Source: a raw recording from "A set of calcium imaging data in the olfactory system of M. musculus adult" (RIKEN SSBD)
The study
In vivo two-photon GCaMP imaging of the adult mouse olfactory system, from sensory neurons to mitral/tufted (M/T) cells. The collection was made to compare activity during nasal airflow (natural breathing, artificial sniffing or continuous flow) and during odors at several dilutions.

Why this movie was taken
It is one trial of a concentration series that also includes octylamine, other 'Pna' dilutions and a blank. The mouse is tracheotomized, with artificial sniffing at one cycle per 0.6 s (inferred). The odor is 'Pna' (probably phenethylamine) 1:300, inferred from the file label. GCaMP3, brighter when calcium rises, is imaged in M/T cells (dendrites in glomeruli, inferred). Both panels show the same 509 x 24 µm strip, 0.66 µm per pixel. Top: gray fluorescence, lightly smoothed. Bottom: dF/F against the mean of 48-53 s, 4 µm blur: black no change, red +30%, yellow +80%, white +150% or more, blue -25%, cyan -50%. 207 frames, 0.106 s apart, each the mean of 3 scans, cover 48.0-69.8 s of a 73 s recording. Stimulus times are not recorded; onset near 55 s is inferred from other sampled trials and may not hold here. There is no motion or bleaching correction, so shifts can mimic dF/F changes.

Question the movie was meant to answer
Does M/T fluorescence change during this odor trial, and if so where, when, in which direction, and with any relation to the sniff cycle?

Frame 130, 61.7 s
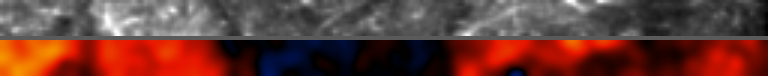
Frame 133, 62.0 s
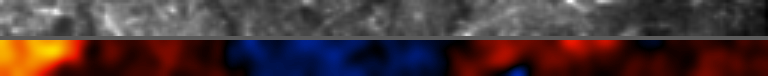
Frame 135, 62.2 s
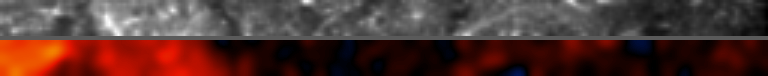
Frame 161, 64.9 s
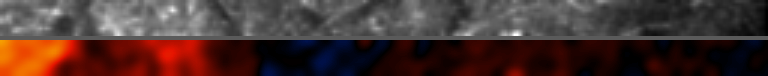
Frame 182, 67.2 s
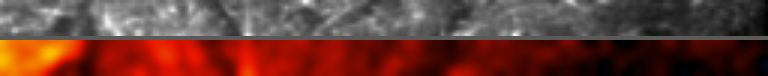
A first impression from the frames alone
Two-wave response with a collapse just after presumed odor offset and a larger second maximum about 5 s later. Seen: calcium peaks near +63% at 61.9 s, falls to about +15% at 62.7 s, then rises over several sniffs to about +71% at 66.7 s behind a fixed border. Simple clearance of odor should only decline. Inference: candidates are lingering amine in mucosa, a second odor arrival from tubing, relief of sensory neurons from strong-stimulus block, or rebound through bulb circuits. From my notes, weaker Pna trials also dip and partly recover but return to baseline sooner, which favours a dose-dependent residue. The blank also shows a rise to about +20%, so contamination or airflow may contribute.

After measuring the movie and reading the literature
Odor response dips, then peaks after odor ends
In one trial, one patch of a mouse's smell centre dropped sharply when a strong amine odor apparently stopped, then climbed over about four seconds to a higher level than during the odor; two weaker trials showed the drop but no larger second peak, and the cause was not tested.

The larger second wave is real in one glomerulus, in 1 of 5 movies and the only trial at this dose. Its cause is untested: there are no stimulus times, odor detector, axon signals or repeat trials.

In Pna 1:300 the sniff-averaged M/T signal at the left end of the strip is +53% at 61.9 s, +25% at 62.8 s and +64% at 66.7 s. All six sub-regions agree. Lateral shift is at most 0.2 um, no frames repeat, and neighboring structure correlates 0.93-0.98 with baseline at dip and second peak. Averaging and blur are far shorter than the waves. Relative to quiet baseline, fall and rise are about 9 and 14 SD, but the response itself has in-odor steps of -0.10 and +0.17, so those figures flatter it.

The first peak rides on a plateau near 0.36. An event at presumed offset brightens 9, 4, 9 and 5 of 12 columns in the four odor trials and none in the blank. A fall of 0.25-0.29 in one sniff follows in 3 of 3 Pna trials, not in octylamine or blank. In octylamine a different glomerulus goes 0.69, 0.49, 0.68 at the same time, so offset dip and recovery are not unique to this one.

Lingering odor is my leading account. The tail outlasts offset by several seconds in 3 of 3 Pna trials. In 1:300 the second wave is sniff-locked with a 196 ms lag, against 98 ms in odor, while a neighbor's phase is unchanged. Yet a graded dose rule failed: 1:900 and 1:8100 both take 4.9 s to fall below 0.1. Only 1:300 stands apart.

Why it climbs is inference. Late in odor the response is lower at stronger dose (0.36, 0.52, 0.59), which suggests suppression by the strong stimulus and release afterwards; but early in odor the doses differ little (0.24, 0.30, 0.30), and the tail's lag is unlike the 57 ms of the weak stimulus. Airflow alone modulates these tufts, so sniff locking does not prove odor drive. A second odor arrival is weakly opposed by the absence of a re-rise in G4, which had adapted. Bulb rebound and a single-trial fluctuation or order effect remain. The blank has no late wave. Inhibition by G2 is contradicted by the weaker trials.

The nearest opened paper, PMC13066794, already reports seconds-long post-odor activity in M/T glomeruli; PMC8059884 reports prolonged and biphasic inputs. What remains is one glomerulus in one trial that dips and then exceeds its in-odor level. The likely source paper could not be opened, so it may be plotted there.

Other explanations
1. Bulb rebound or OFF response without odor, about 18%. For: neighbors suppressed during odor recover or overshoot; in octylamine, glomerulus G3 goes 0.69, 0.49 (62.6 s), 0.68 (65.2 s), so dip and recovery are not special to one glomerulus or odor. Against: slow rise over about 4 s, sniff-locked with a shifted phase.
2. Second odor arrival from tubing, about 12%. Needs a detector, not available. Against, weakly: G4, which responds at all three Pna doses, does not re-rise (0.06 at 4-6 s after offset in 1:300), but it had adapted.
3. Chance slow fluctuation, adaptation or order effect, about 11%. For: single trial, and in-odor steps of -0.10 and +0.17. Against: sustained rise over several sniffs.
4. Lateral inhibition from neighbor G2 alone, about 2%. Post-offset correlation is -0.73 in 1:300 but +0.94 and +0.89 in 1:900 and 1:8100.
5. Contamination or airflow as in the blank, about 1%. The blank's rise is confined to the odor window (cycle mean up to about 0.13) and then stays at or below zero, -0.08 to 0.00.
6. Motion, focus, bleaching or display, about 1%.

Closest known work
Nearest, opened: PMC13066794 (passages). M/T glomerular activity persists for seconds after odor in mice, mostly in ensembles different from and anticorrelated with the ON ensemble, with odor timing checked by a photoionization detector. What is left as new: one glomerulus in one trial that is active in odor, dips, then exceeds its in-odor level.
PMC8059884 (opened, passages): glutamate input to M/T dendrites can be prolonged after offset, facilitating or biphasic. Passages read do not describe a dip followed by a larger post-odor maximum.
PMC3578271 (opened, passages): OFF responses in juxtaglomerular interneurons; different cells.
PMC6397952 (opened, passages): a subset of M/T cells signal concentration decrements; within-sniff steps.
PMC5890244 (opened, passages): sister M/T cells show diverse concentration-dependent responses; first sniff only.
PMC4672005 (not opened, abstract opening): M/T time courses change with concentration and adaptation.
PMC6175855 and PMC8474650 (opened with word search): no match in passages returned.

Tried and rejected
Withdrawn after re-check: 'tail longer at stronger dose' as a graded rule (1:900 and 1:8100 both take 4.9 s), and 'strip-wide' for the offset event (4-9 of 12 columns, some falling). Gray-panel dF/F exaggerates amplitudes because display contrast subtracts a black level, so color-panel values are used. Left-region registration was unreliable in octylamine and is not used. Edge subtraction adds inverted neighbor airflow signal, so phases are unsubtracted core values. Different neurons within the glomerulus making the two waves: no sign at this resolution (pattern correlation 0.98), not excluded. G2 inhibition as a general cause: contradicted by positive correlations in weaker trials. First script failed on an import.
Could processing make it? 3-scan averaging (0.106 s) and 4 um blur are too short and too small to make waves of seconds; no projection is involved. The dF/F baseline sets scale, not the order of peaks. The excerpt ends at 69.8 s, so return to baseline in 1:300 is unseen, and detector offset is not subtracted, so absolute dF/F is approximate.

